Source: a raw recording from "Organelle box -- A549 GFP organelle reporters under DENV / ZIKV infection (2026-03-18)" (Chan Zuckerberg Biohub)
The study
Live A549 human lung adenocarcinoma cells, each well carrying one GFP-tagged organelle marker, were imaged in 3D every 6 h on a spinning-disk confocal. Wells were infected with Dengue virus, infected with Zika virus, or left uninfected (two wells). The collection was made to follow organelle markers and cell morphology over time with and without infection.

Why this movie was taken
It is one uninfected control field, well A4, of 17 uninfected fields with this marker (9 fields for each virus). Left panel: GFP-tagged ATG101, a marker for autophagosome formation sites, as a maximum projection that may not span the cells' whole depth, shown with gamma 0.7; the brightest parts can saturate. Right panel: label-free phase of the same field, one plane. Scale 0.353 µm per pixel. There are only 4 frames, at 0, 6, 12 and 18 h after the first; filming began a few hours after virus was added to the infected wells. Cells can move, divide or detach unseen between frames. Contrast is fixed across the set; bleaching, drift and focus are uncorrected. The field was not chosen for any event.

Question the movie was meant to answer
In uninfected cells, how do the ATG101 signal's distribution and brightness, and the cells' number, shape and arrangement, compare across the four time points?

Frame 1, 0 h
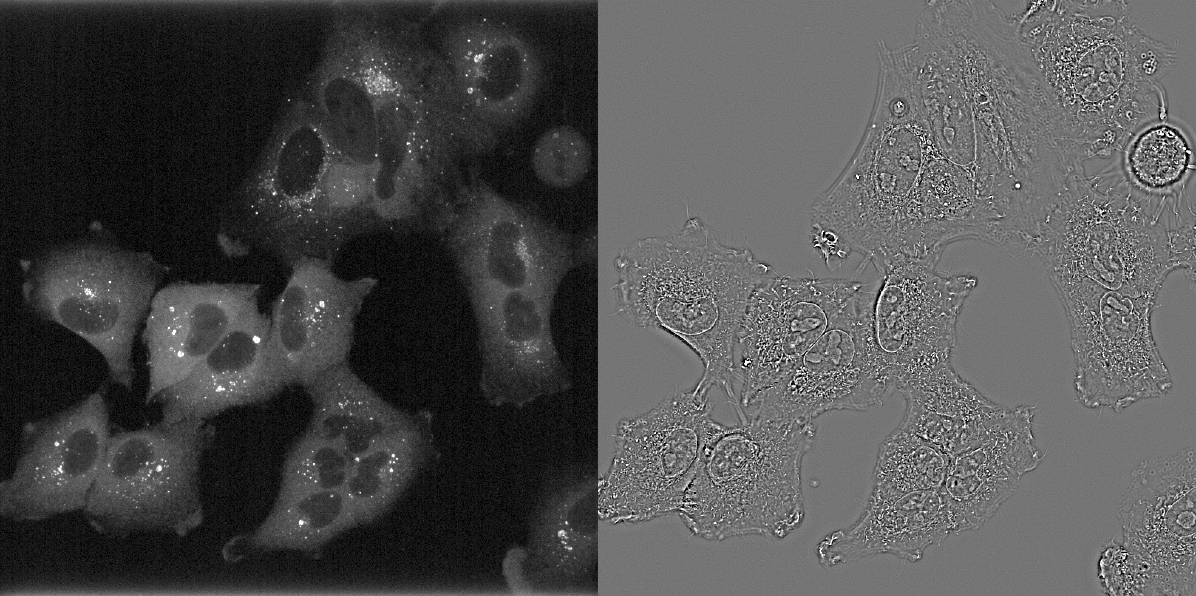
These A549 lung carcinoma cells carry GFP on ATG101, which binds and stabilises ATG13 within the ULK1-ATG13-FIP200 complex that starts autophagy. In other work, this complex is mostly spread through the cytosol when nutrients are plentiful. When mTORC1 activity falls, or a local cargo calls for it, the complex gathers briefly on ER-associated sites where a phagophore forms. Dengue and Zika viruses remodel ER membranes and interact with autophagy, so this uninfected field supplies the baseline over 18 h.

The cells are at that baseline now: ATG101 fills the cytoplasm diffusely, is largely excluded from nuclei, and also concentrates in puncta, mostly beside the nucleus. The small dots fit basal initiation sites. The largest clumps, about 2 to 3 µm across and a few with dimmer centres, are probably clustered sites, tagged-protein aggregates or lysosomal material, because single initiation sites are usually smaller; one frame cannot measure autophagic flux. Diffuse signal and puncta number differ between neighbours, suggesting uneven expression and autophagic state.

The cells grow as subconfluent, loosely touching islands, well spread and with ruffled or tapered edges, leaving about 40% of the substrate open to move into. Several nuclei sit close together in the lower island, from either packed cells or a multinucleate one. One cell is rounded up and held by retraction fibres, with a faint ATG101-poor band across its middle and only a few small puncta, so it is probably in mitosis, near metaphase.

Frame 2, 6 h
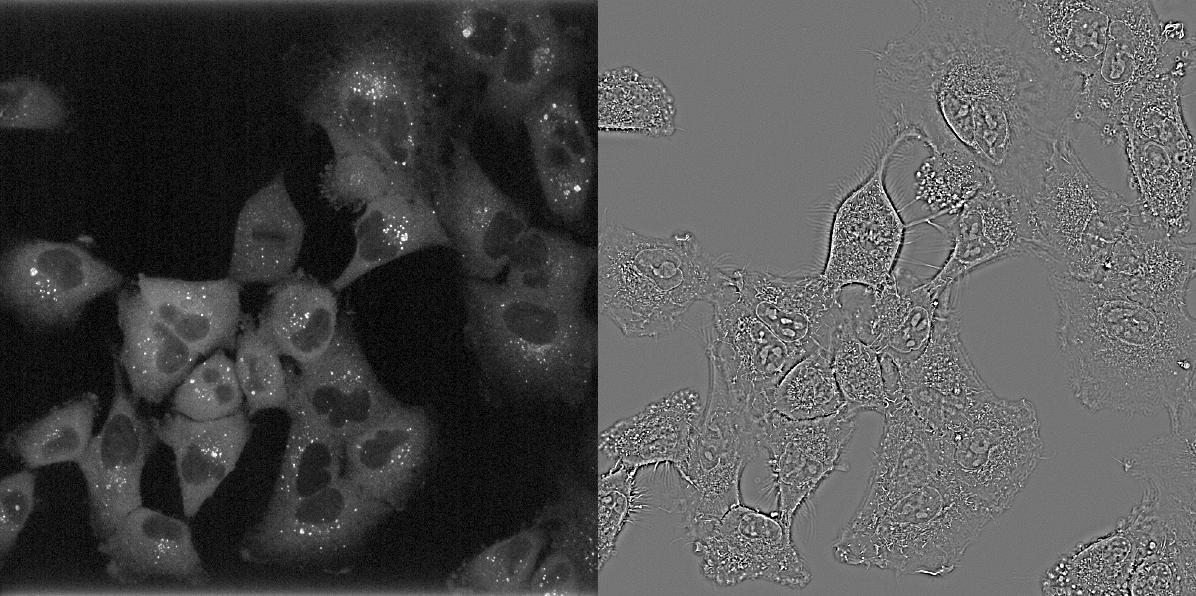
The population is proliferating and rearranging while its autophagy baseline holds. Nuclei in the field rise from roughly 18 to about 30, but division and migration into view both contribute, and 6 h is too long to link most individuals. Where the rounded mitotic cell stood, an elongated body now holds two adjacent nuclei with puncta toward its opposite ends, probably its two daughters.

One cell above the central island is in mitosis: ATG101 is excluded from a straight central bar, the expected shape of a metaphase plate seen edge-on, and retraction fibres anchor the cell to the substrate. Its puncta are small and scattered and the brightest kind is missing, probably because microtubules have reorganised into a spindle. In other work, CDK1 phosphorylates ULK1 and ATG13 in mitosis, but one group finds initiation repressed (PMC7138195) and another finds mitotic autophagy promoted (PMC7282624); one cell cannot decide here. Small, closely apposed cells below may be recent products of division; one has two compact nuclei, as if cytokinesis had failed. The granular, blebbed cell nearby, with no clear nucleus, could be exiting mitosis or dying.

Elsewhere ATG101 remains diffuse, with mostly perinuclear puncta at similar density and brightness, so there is no field-wide shift in initiation. The lower island has spread, and its closely spaced nuclei still do not distinguish packed cells from multinucleation.

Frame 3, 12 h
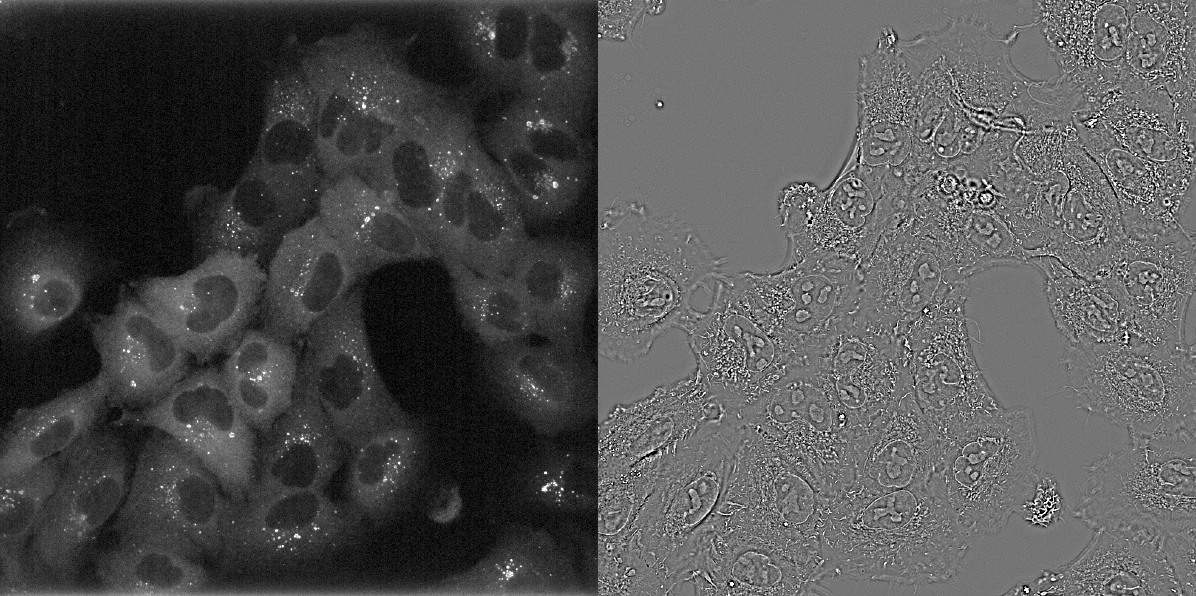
The A549 cells are knitting into a continuous sheet, now mainly through spreading and rearrangement, because the number of nuclei has risen only slightly since 6 h. The narrow bridges and fibres that linked the central island to the upper group have widened into broad contacts, leaving a smaller pocket of bare substrate, roughly 2,000 µm². No metaphase plate remains; two flattened interphase cells near the mitotic cell's former position could be its daughters, but the link is unproven. The probable daughters of the earlier rounded cell have spread, with their nuclei still side by side and puncta on outward faces.

ATG101 keeps its basal pattern: a diffuse cytosolic pool plus puncta, which in several cells gather in the nuclear indentation. This is probably the centrosomal region, where microtubule transport also concentrates lysosomes, so these clusters need not all be initiation sites. One small central cell appears binucleate, with puncta between its two nuclei, and probably matches the two-nucleus cell seen earlier. Slightly lower diffuse signal in some central cells could reflect flattening or bleaching as well as lower expression.

A row of refractile bodies lies where the blebbed cell was, which favours death over mitotic exit for that cell. A wrinkled body at the edge of the lower island, with diffuse ATG101 and neither nucleus nor puncta, could be a dying fragment or a folded, retracting cell edge. Loss is limited while the sheet fills in.

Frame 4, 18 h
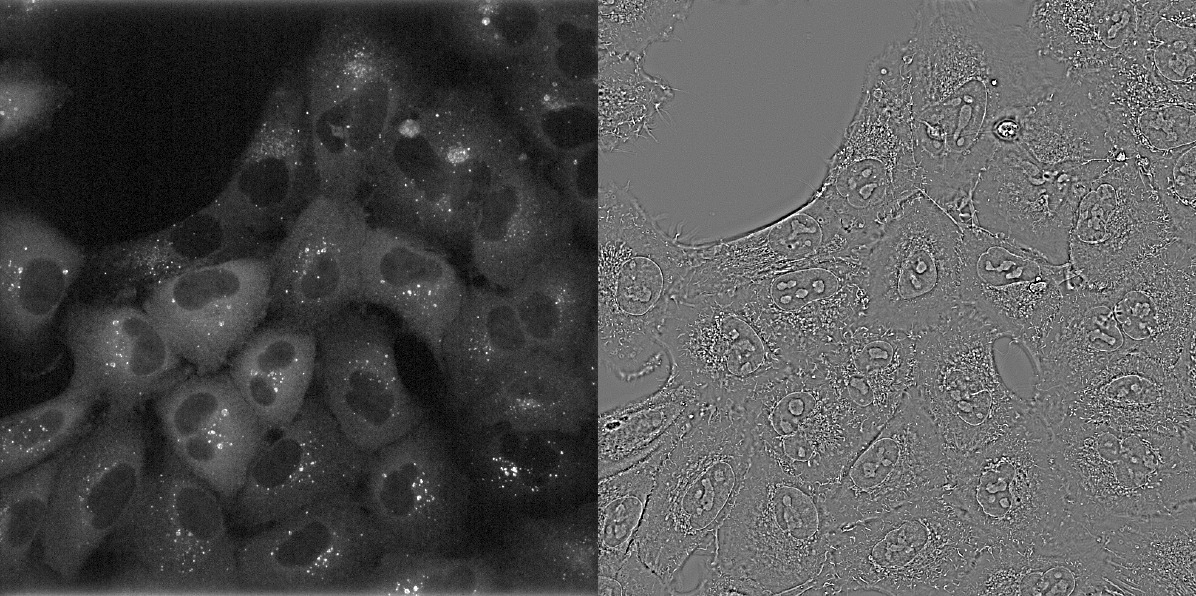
The A549 cells are closing their remaining gaps. Those around the enclosed pocket have spread inward, leaving only a slit of about 100 µm², and the edge cell at the left has widened its thin bridges to the sheet into a broad contact. The larger open area persists, bordered by a smooth, concave, elongated cell edge, probably under tension from contractile actin. I see no clear mitosis and almost no rise in nuclei, so spreading and migration explain much of the closure.

ATG101 remains diffuse with perinuclear puncta. In two central cells the puncta have changed side together with the nuclear indentation, though in one they are now looser, supporting positioning around a perinuclear organising centre. Some larger puncta, 2 to 3 µm across, appear as rings, as a few did from the start, suggesting ATG101 around vesicles or cargo, though lysosomal identity remains possible. Diffuse signal is weaker in many cells, while the field's summed diffuse signal barely changes as the cells cover more substrate, so spreading thinner is a likely cause; no field-wide rise in initiation is apparent.

The small central cell keeps two nuclei in one cytoplasm, strengthening binucleation. Its neighbour's lobed nucleus now shows two outlines, from deeper lobing or a second nucleus. Two closely spaced nuclei in the lower island have moved apart, favouring neighbouring cells there. The wrinkled body beside that island is gone; a compact, ATG101-positive body over the upper group is probably dying-cell debris.

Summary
ATG101 stabilises ATG13 within the ULK1 complex, which in other work gathers from the cytosol onto ER-associated sites to start autophagosomes. Here the cells kept what looks like a basal state for 18 h: a diffuse cytoplasmic pool largely excluded from nuclei, plus puncta, mostly perinuclear. The larger puncta may include aggregates or lysosomal material.

Around this steady pattern, the population changed. At 0 h the cells formed well-spread, loosely touching islands, and one rounded cell was probably in mitosis. At 6 h two adjacent nuclei, probably its daughters, stood in its place, another cell was in apparent metaphase, and many more nuclei were present, so proliferation contributed, along with probable migration into view. By 12 h narrow links between the central and upper groups had become broad contacts, leaving a pocket of bare substrate. By 18 h the bordering cells had spread until only a slit remained, while a smooth, concave, probably tensioned edge lined the larger opening. A blebbed cell at 6 h was replaced by refractile bodies at 12 h, so it probably died; probable debris remained at 18 h. Loss seems limited, though detachment between frames could be missed.

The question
The movie answers this partly. All four frames show diffuse ATG101 with mainly perinuclear puncta, and persistent differences between cells. Bright puncta stay near 7 per 1000 µm² of cell area, with no rise. Diffuse brightness is similar from 0 to 12 h on average, although the brightest regions dim progressively, and is weaker at 18 h. The field's summed diffuse signal does not fall as cells cover more area, and another control field in the same well does not dim, so bleaching alone is unlikely; flattening probably contributes, and focus and lower expression cannot be separated.

Visible nuclei increase from roughly 18 to about 30 by 6 h, then only to about 33 at 12 and 18 h; division and immigration cannot be apportioned. Bare substrate shrinks from about 40% to 13% of the field. Cells change from loosely touching islands (0 and 6 h) to a nearly continuous sheet (12 and 18 h), mostly spread and polygonal or elongated. One field without lineage tracking or flux measurement cannot define the population's normal range.

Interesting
1. Some large ATG101 puncta, 2 to 3 µm across, look like rings, in every frame and not only late. ATG101 could sit on vesicle rims, or tagged protein could accumulate around lysosomes. In other cells its partner ATG13 surrounds mitochondria being engulfed, in waves of under a minute (PMC6739445). I am fairly sure of the rings, unsure of their identity. Test with LC3, WIPI2, LAMP1 and mitochondrial co-imaging, bafilomycin, and antibody against endogenous ATG101.

2. The metaphase-like cell at 6 h has small, scattered puncta and no perinuclear cluster, and the rounded cell at 0 h has only a few small ones. Loss of the interphase microtubule centre could disperse them, or initiation could fall in mitosis, which one group reports (PMC7138195) and another disputes (PMC7282624). Confidence is moderate for the dispersal, low for the cause. Test by imaging many divisions every few minutes with DNA and tubulin markers, comparing CDK1 and microtubule inhibitors.

3. A small central cell, probably the same one from 6 to 18 h, keeps two nuclei, with puncta between them at 12 and 18 h. Failed cytokinesis or fusion could explain it, with one shared organising centre gathering the puncta. Binucleation is likely; its origin is unknown. Test with membrane and centrosome labels and continuous lineage imaging.

